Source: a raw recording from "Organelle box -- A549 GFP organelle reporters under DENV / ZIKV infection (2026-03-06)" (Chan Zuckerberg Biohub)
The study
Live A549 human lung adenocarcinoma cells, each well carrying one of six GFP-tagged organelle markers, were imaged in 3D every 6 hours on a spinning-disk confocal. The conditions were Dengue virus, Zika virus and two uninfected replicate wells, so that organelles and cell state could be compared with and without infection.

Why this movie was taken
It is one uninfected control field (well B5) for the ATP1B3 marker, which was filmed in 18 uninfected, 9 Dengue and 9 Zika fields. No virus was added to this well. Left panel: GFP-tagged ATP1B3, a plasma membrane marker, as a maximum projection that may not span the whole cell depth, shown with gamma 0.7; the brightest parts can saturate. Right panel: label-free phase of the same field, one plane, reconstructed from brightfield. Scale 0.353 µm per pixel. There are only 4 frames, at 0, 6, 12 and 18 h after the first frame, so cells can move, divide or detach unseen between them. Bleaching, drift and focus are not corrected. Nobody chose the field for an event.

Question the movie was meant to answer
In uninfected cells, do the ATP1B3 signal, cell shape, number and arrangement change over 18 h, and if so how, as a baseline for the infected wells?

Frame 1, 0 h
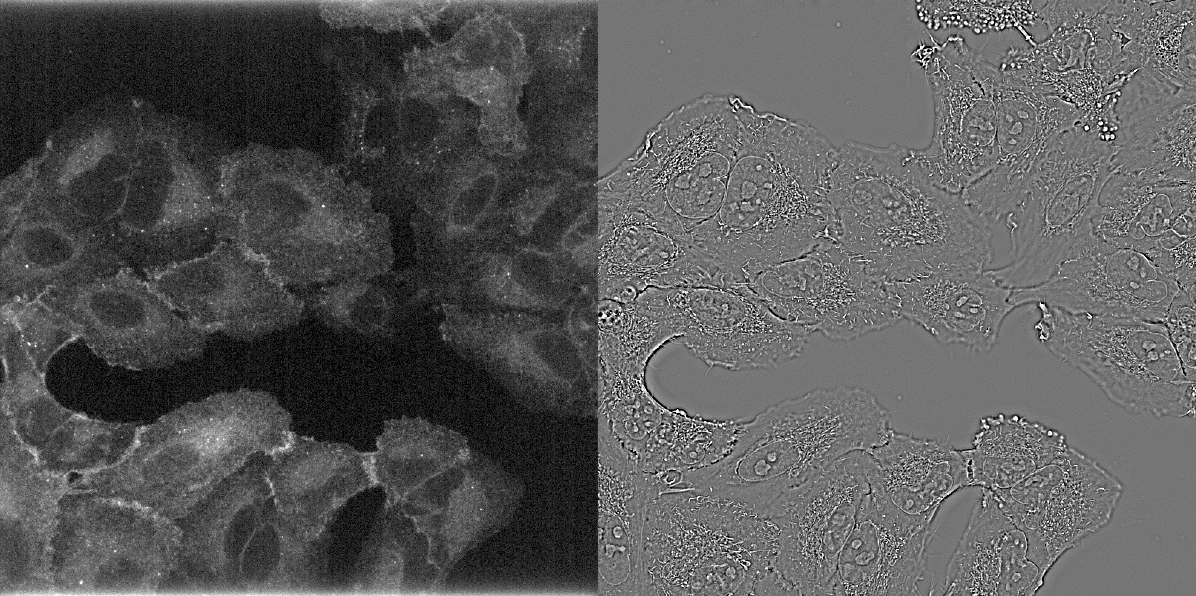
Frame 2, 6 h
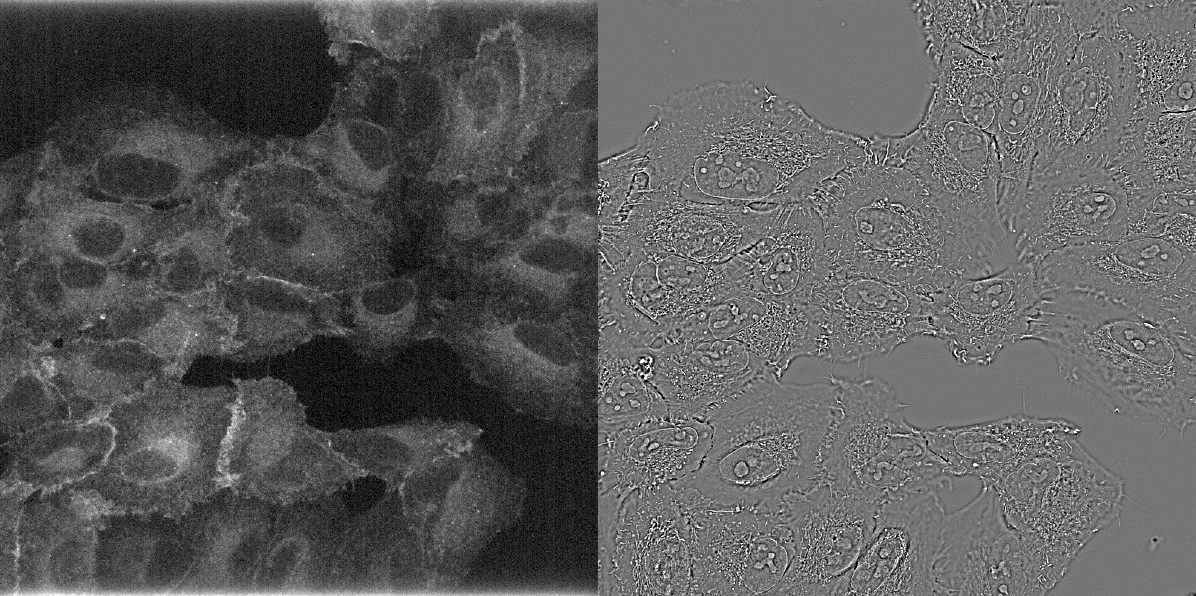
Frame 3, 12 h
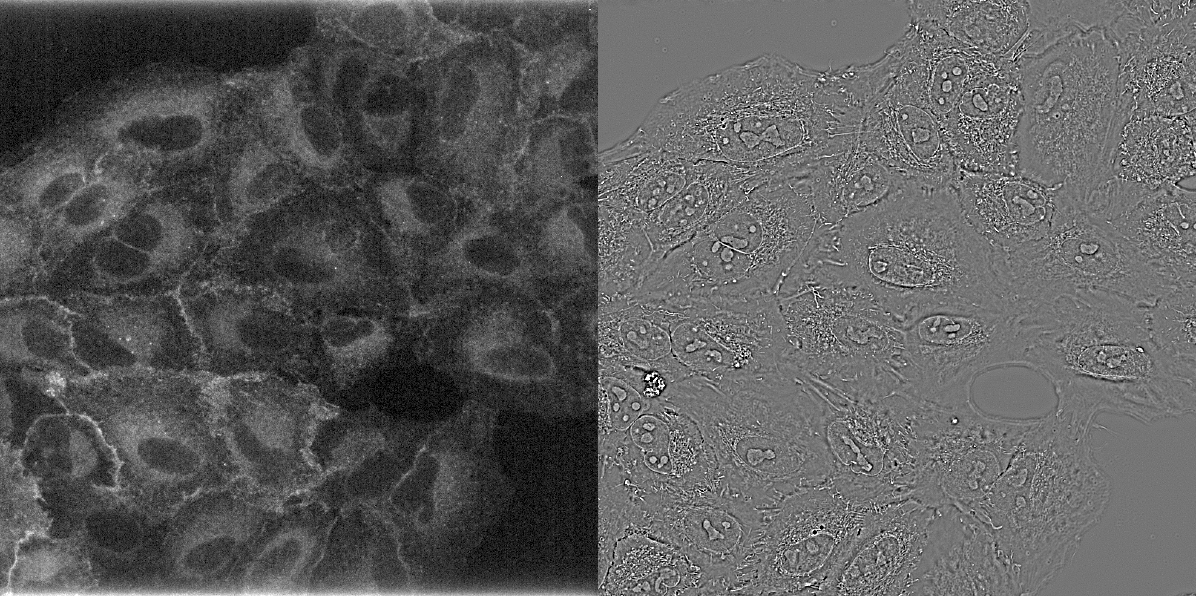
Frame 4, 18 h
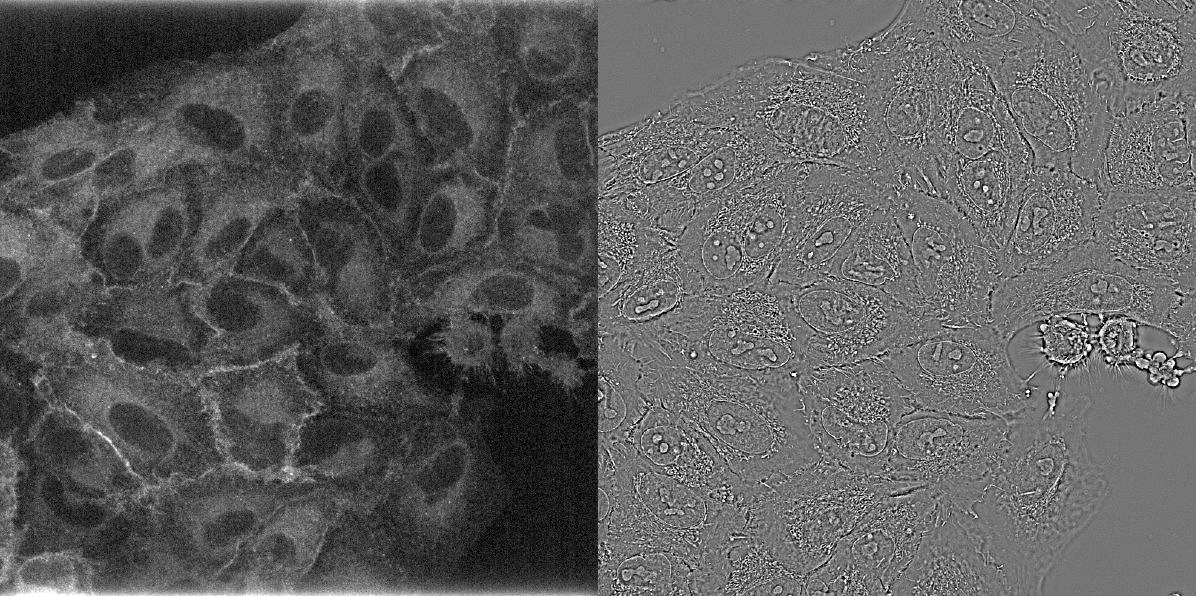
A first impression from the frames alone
A spread bridging cell is replaced by two rounded, spiky cells and the nearly closed sheet reopens. Seen: at 12 h a spread cell holds one bank of the oval hole. At 18 h two rounded, phase-bright cells with ATP1B3-positive spikes sit near its former nucleus, with bare substrate around them, while the opposite bank still advances over most of the hole. Known from other work: mitotic rounding withdraws lamellae and leaves retraction fibres along which daughters respread. Inference: a division at a one-cell-wide bridge may be enough to reopen a gap in a healthy sheet, so closure would depend on cell-cycle timing as well as crawling and tension. The earlier notes report a similar replacement at a gap edge in another field. Death of one or both cells is not excluded.

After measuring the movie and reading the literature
An edge cell probably divides, baring its footprint
At the edge of a gap in uninfected lung cells, one flat cell was replaced within 6 hours by two round cells tethered by fine threads, most likely daughters of a division, with about 700-850 square micrometres of dish newly bare while the neighbouring hole mostly closed.

First, what could not be tested. Nothing here labels chromatin or death, frames are 6 h apart and the pair appears in the last one. Division is therefore inferred, and its effect on gap closure is untested.

Between 12 and 18 h, in an uninfected A549 sheet, a flat cell forming one bank of an oval hole disappears. Near its place are two round, phase-bright cells joined by a narrow link, with ATP1B3-positive fibres crossing blank substrate. This is one event. GFP shows no drift and both channels agree, so drift or projection cannot have produced the pair or the larger pockets.

About 690-840 µm² becomes bare in that corner. Of this, 74-78% lies in the lost cell's outline, but that outline already makes up 58-60% of the covered area there, so the enrichment is about twofold. Near the pair 482 µm² opened; other edge windows of this movie reached at most 92 in the same interval and 349 earlier. One other uninfected field exceeded 482, in 5 of 430 overlapping windows. The opening is large for this field but does not identify division.

'The nearly closed sheet reopens' is not supported. The field was already open beyond a thin strip, the oval hole was mostly covered (615 of 731 µm²), and whole-field bare area rose at one threshold and fell at three.

Division caught near its end is still the best explanation, at about 0.8. The linked pair and outward fibres fit it, and the simplest matching of nuclei leaves the pair about 11 µm from the lost nucleus; the swapped match needs 26-29 µm moves (read). Blebs, unequal sizes and a pair position slightly against the local flow speak against it or leave death open.

One of five other movies repeats the pattern, but its local bare area fell overall. Two doublets among packed cells opened 0-29 µm². A lone rounded cell in a Zika field leaves similar pockets, so fibres and pockets are not proof of division. These few events were chosen by eye.

The dataset has no paper. The nearest paper opened reports leaks beside dividing MDCK cells, particularly in telophase; another describes retraction fibres and return of daughters to the mother's footprint. What is left is two A549 edge examples, not a new principle. They are useful as a caution that rounded, fibre-bearing cells beside bare pockets occur in uninfected wells. Filming every few minutes with histone and death labels would decide.

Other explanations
1. Death, stress or detachment rounding of one or two cells (about 0.12). For: clear blebs; ZIKV_6 lone rounded cell with fibres and bare pockets; detachment rounding is reported to resemble mitotic rounding (abstract of PMC10165398). Against: adjacent linked pair, bodies largely intact, a matching pair in uninfected2_2. Blebbing is also normal in cytokinesis and early respreading (established knowledge). 
2. The upper neighbour divided and the bridge cell became the spread cell above (about 0.05): still a division, of another cell. Against: larger moves, one against the local flow. 
3. Two unrelated cells arrived while the spread cell left (about 0.02). The right image edge is close, so not excluded. 
4. Drift, focus, projection or bleaching artefact (below 0.01) for the pair and larger pockets: zero GFP shift, and both channels agree. 
Separate rival for the bare area: ordinary edge movement; openings up to 636 µm² occur in windows of other uninfected fields (what happened in those windows was not inspected).

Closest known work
Nearest: PMC11744050 (Le 2025; opened passages). Same: breaches beside dividing cells, many leaks in wild-type-rescued MDCK cells, particularly during telophase; it also cites Monster 2021 for gaps when a junction mutant cannot recruit vinculin (not opened). Differs: confluent MDCK, small junction leaks seen with a substrate dye, not bare substrate at a free edge. 
PMC7614879 (Ganguli 2023; opened passages). Same: mitotic cells de-adhere, stay tied by retraction fibres, and daughters respread into the mother's footprint. Differs: MCF10A, and no gap closure in the passages read. 
PMC10104879 (opened passages): mitotic cells weaken matrix adhesion and strengthen cell-cell adhesion. Differs: adhesion-force measurements, no gaps in the passages read. 
Abstract only: PMC6122981 (cells retract before division), PMC10165398 (detachment rounding looks similar), PMC13469578 (spontaneous monolayer holes), PMC12528690 (apoptotic footprint). 
Left as new: only two examples, at free edges of A549 sheets, with ATP1B3-labelled fibres.

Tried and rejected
Phase registration failed. A rounded-cell detector from local phase contrast did not separate visible doublets from granular cells, so no division rates are claimed. GFP threshold 42 merged the hole with other dark areas. The a check control windows could overlap the event; replaced in a check. The 74-78% footprint share looked strong until compared with its 58-60% base rate. GFP content of mother and pair was not compared, as a maximum projection is not conserved. A sixth movie was refused at the limit. Searches on mitosis and barriers gave no direct match in a check and PMC11744050; a check and the gap-closure, footprint and hole searches gave no report of edge division reopening a gap.

